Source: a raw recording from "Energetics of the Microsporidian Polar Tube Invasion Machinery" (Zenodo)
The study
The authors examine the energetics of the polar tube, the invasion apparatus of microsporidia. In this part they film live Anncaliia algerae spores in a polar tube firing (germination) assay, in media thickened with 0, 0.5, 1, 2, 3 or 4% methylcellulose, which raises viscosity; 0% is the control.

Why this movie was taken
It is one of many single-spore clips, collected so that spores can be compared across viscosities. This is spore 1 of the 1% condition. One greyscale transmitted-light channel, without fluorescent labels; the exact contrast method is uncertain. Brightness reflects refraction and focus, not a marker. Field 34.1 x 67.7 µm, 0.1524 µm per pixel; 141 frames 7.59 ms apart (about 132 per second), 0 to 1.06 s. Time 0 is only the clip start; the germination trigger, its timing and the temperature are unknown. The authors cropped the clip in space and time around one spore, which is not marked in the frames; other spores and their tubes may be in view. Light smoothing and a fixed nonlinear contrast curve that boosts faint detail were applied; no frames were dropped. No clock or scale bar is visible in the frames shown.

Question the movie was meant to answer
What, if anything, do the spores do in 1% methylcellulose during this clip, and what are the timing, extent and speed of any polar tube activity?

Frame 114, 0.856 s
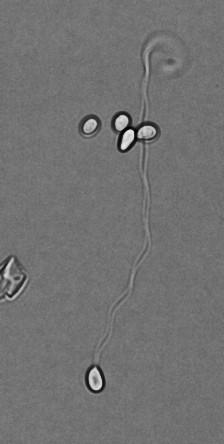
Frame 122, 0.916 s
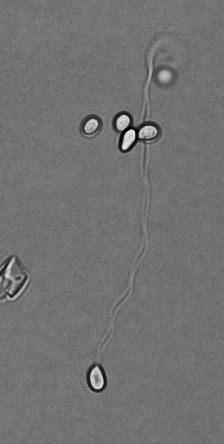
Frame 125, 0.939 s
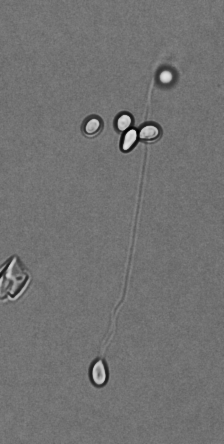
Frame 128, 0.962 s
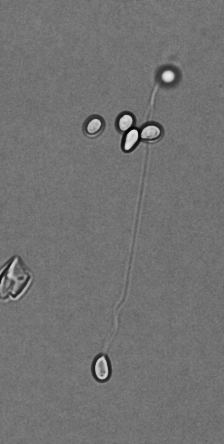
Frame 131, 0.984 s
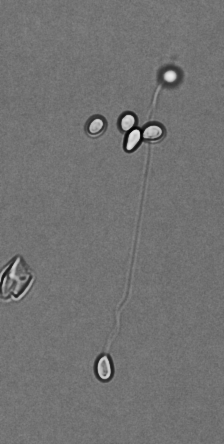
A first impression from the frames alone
Presumed sporoplasm appears too fast to fit simple filling through a narrow tube. Seen: no round body is visible at 0.878 s, a pale patch is there at 0.893 s, and a body with a core about 2 µm wide is there by 0.909-0.916 s. Inference: a 2 µm sphere holds about 4 µm³. Passing that in about 20 ms through an assumed 0.1 µm lumen needs roughly 25 mm/s, and through an assumed 0.4 µm lumen about 1.6 mm/s, both far above the 200-270 µm/s peak tip speed. So the body probably formed earlier out of focus, swelled with water after exit, passed through a strongly distended tube, or looks larger than it is because of defocus. Each option says something different about delivery.

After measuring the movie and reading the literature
Parasite cargo inflates at tube tip within 0.1 second
In one clear movie the ball of parasite material at the end of a fired tube visibly inflates over about 80 milliseconds, and in the movie in question it also builds up gradually rather than popping up in 20 milliseconds, so its speed alone does not rule out simple delivery through the tube.

When a microsporidian fires, its infectious cell must pass through a tube about a tenth of a micrometre wide. The first reader saw a round body appear at the tube end within about 20 ms and argued that simple flow was too slow to fill it. The decisive tests cannot be run here: there is no focus series, true body volume, lumen width or osmotic test.

The body is real, but the timing was read from sparse frames. Its signal starts around frames 115-118 and plateaus at frame 126: about 46 ms for the 10-90% rise, 80 ms in all. The core widens at a fixed place and neighbouring spores keep focus, which makes a ready-made body moving into focus unlikely but not impossible, as the zero-crossing size barely changes and the tip's own height is unknown.

A body appears in 3 of 6 movies, and rises over several frames in all 3. Inflation is directly visible in 1 of 3, the only one near focus: in 1% spore 5 a small bead emerges at frame 247 and swells through a pear shape into a ball by frame 258, about 83 ms. In the 4% movie the body appears over 30-60 ms. Three clips end without one.

Is the flow surprising? Tip speed does not limit flow in a finished tube. An assumed 1.4-4.2 µm3 through a 140 nm lumen needs 1.1-3.3 mm/s, at 1-3 atm for water viscosity or 53-159 atm at the authors' assumed 0.05 Pa.s; a 100 nm lumen would need 200-610 atm. The authors' 60-300 atm is for firing, not this step. So faster-than-tip flow is probable, but 'too fast for filling' is not established. Swelling remains open: the focused ball's raw outer volume exceeds that of a whole spore, though an optical rim inflates it and late growth is confounded by focus. Tube widening is reported in other species and untested here.

Cargo emergence as a final phase is published for this species; PMC7526891 is nearest and the source paper models the final push. The build-up time is what I did not find, but Frixione 1992 could not be read.

One possible new lead is a dimming front from spore to tip at about 590-840 µm/s in 1% spore 5. It is 1 of 3 movies, covers a chosen 22 µm, vanishes at a lower threshold, runs the other way in the main movie and is absent in the 4% movie. It is a lead, not a result.

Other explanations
1. Constant-size body moving into focus: ~10% in the main movie. Against: neighbours' focus stable, core widens, focused repeat inflates. For: zero-crossing radius is almost constant from f120, the tube end lies out of focus, and neighbours do not report axial motion of the tip itself.
2. Body formed earlier out of focus: ~5%. Template signal below ~0.01 before f115; in the repeat the tip starts bare.
3. Osmotic swelling after exit: ~20% as main cause, ~40% as contributor. For: raw outer volume above spore volume; outer diameter 3.16 to 3.45 µm at f258-263; N. bombycis sporoplasms grow 1.96 to 2.97 µm, but over minutes. Against: most growth occurs before the tube is dim. The late growth is no clean test, since the tube is not fully dim until ~f262 and neighbour outlines enlarge from ~f263 (344 to 413 px).
4. Tube distension: likely contributor, untested here. In other species cargo-filled tubes are >120 nm (up to 190-205 nm) and empty ones thinner; a review cites 100 to 600 nm.
5. Defocus enlarges the apparent body: certain contributor in the main movie; does not itself give the time course.

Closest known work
Nearest: PMC7526891 (opened in parts): A. algerae three phases, roughly circular cargo at the tip, tube waves flatten as cargo emerges, nuclei up to 270 ± 115 µm/s with pauses, tube shortening. What is left: the time the body takes to build up, which I did not find there.
PMC10942582 (opened in parts): same dataset; abrupt second-stage expulsion, buckling volume, pressures. No growth curve found.
PMC10865828 (opened, passages): N. bombycis droplet at tube tip, 'like blowing soap bubbles', enlargement over minutes, tubes 120-205 nm with vesicles. Other species and timescale.
PMC10931468 (opened, passages): V. necatrix, cargo-filled tubes >120 nm, empty ones thinner; same three phases.
PMC10381864 (opened, passages): review; tube widening with cargo.
PMC7021473 (abstract only): N. bombycis sporoplasm 3.64 µm.
Frixione et al. 1992, on sporoplasm expulsion in this species, is cited in PMC7526891 but could not be read; it may already contain the filling time.

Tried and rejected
Front in the main movie: not recovered, trend reversed, tube straightens at f123-126. Front in the 4% movie: few scattered crossings, contrast 8.6 to 8.0. Whole-tube fit in 1% spore 5: r 0.55; the good fits use only 7-29 µm, a range chosen after seeing the data. Spore outline: no step at f112-125 in the main movie (470-483 px), but it falls from 471 (f126) to ~434-441 px (f140-141) while the field drifts, so buckling is neither shown nor excluded. Absolute volume: core, ring and outer definitions differ about tenfold; a stricter outline threshold breaks the ring and jumps between 76 and 326 px. One neighbour outline jumped to 424 px at f248 from segmentation noise.
Processing: the fixed nonlinear curve distorts contrast and clips the focused bead's core, so 10-90% times are of displayed contrast; light smoothing and image alignment are spatial and cannot make a multi-frame rise. A 2D view cannot separate axial tip movement from growth. The front uses 9-pixel-scale smoothing along the tube and a path traced on an average of earlier frames; it does not average over time.

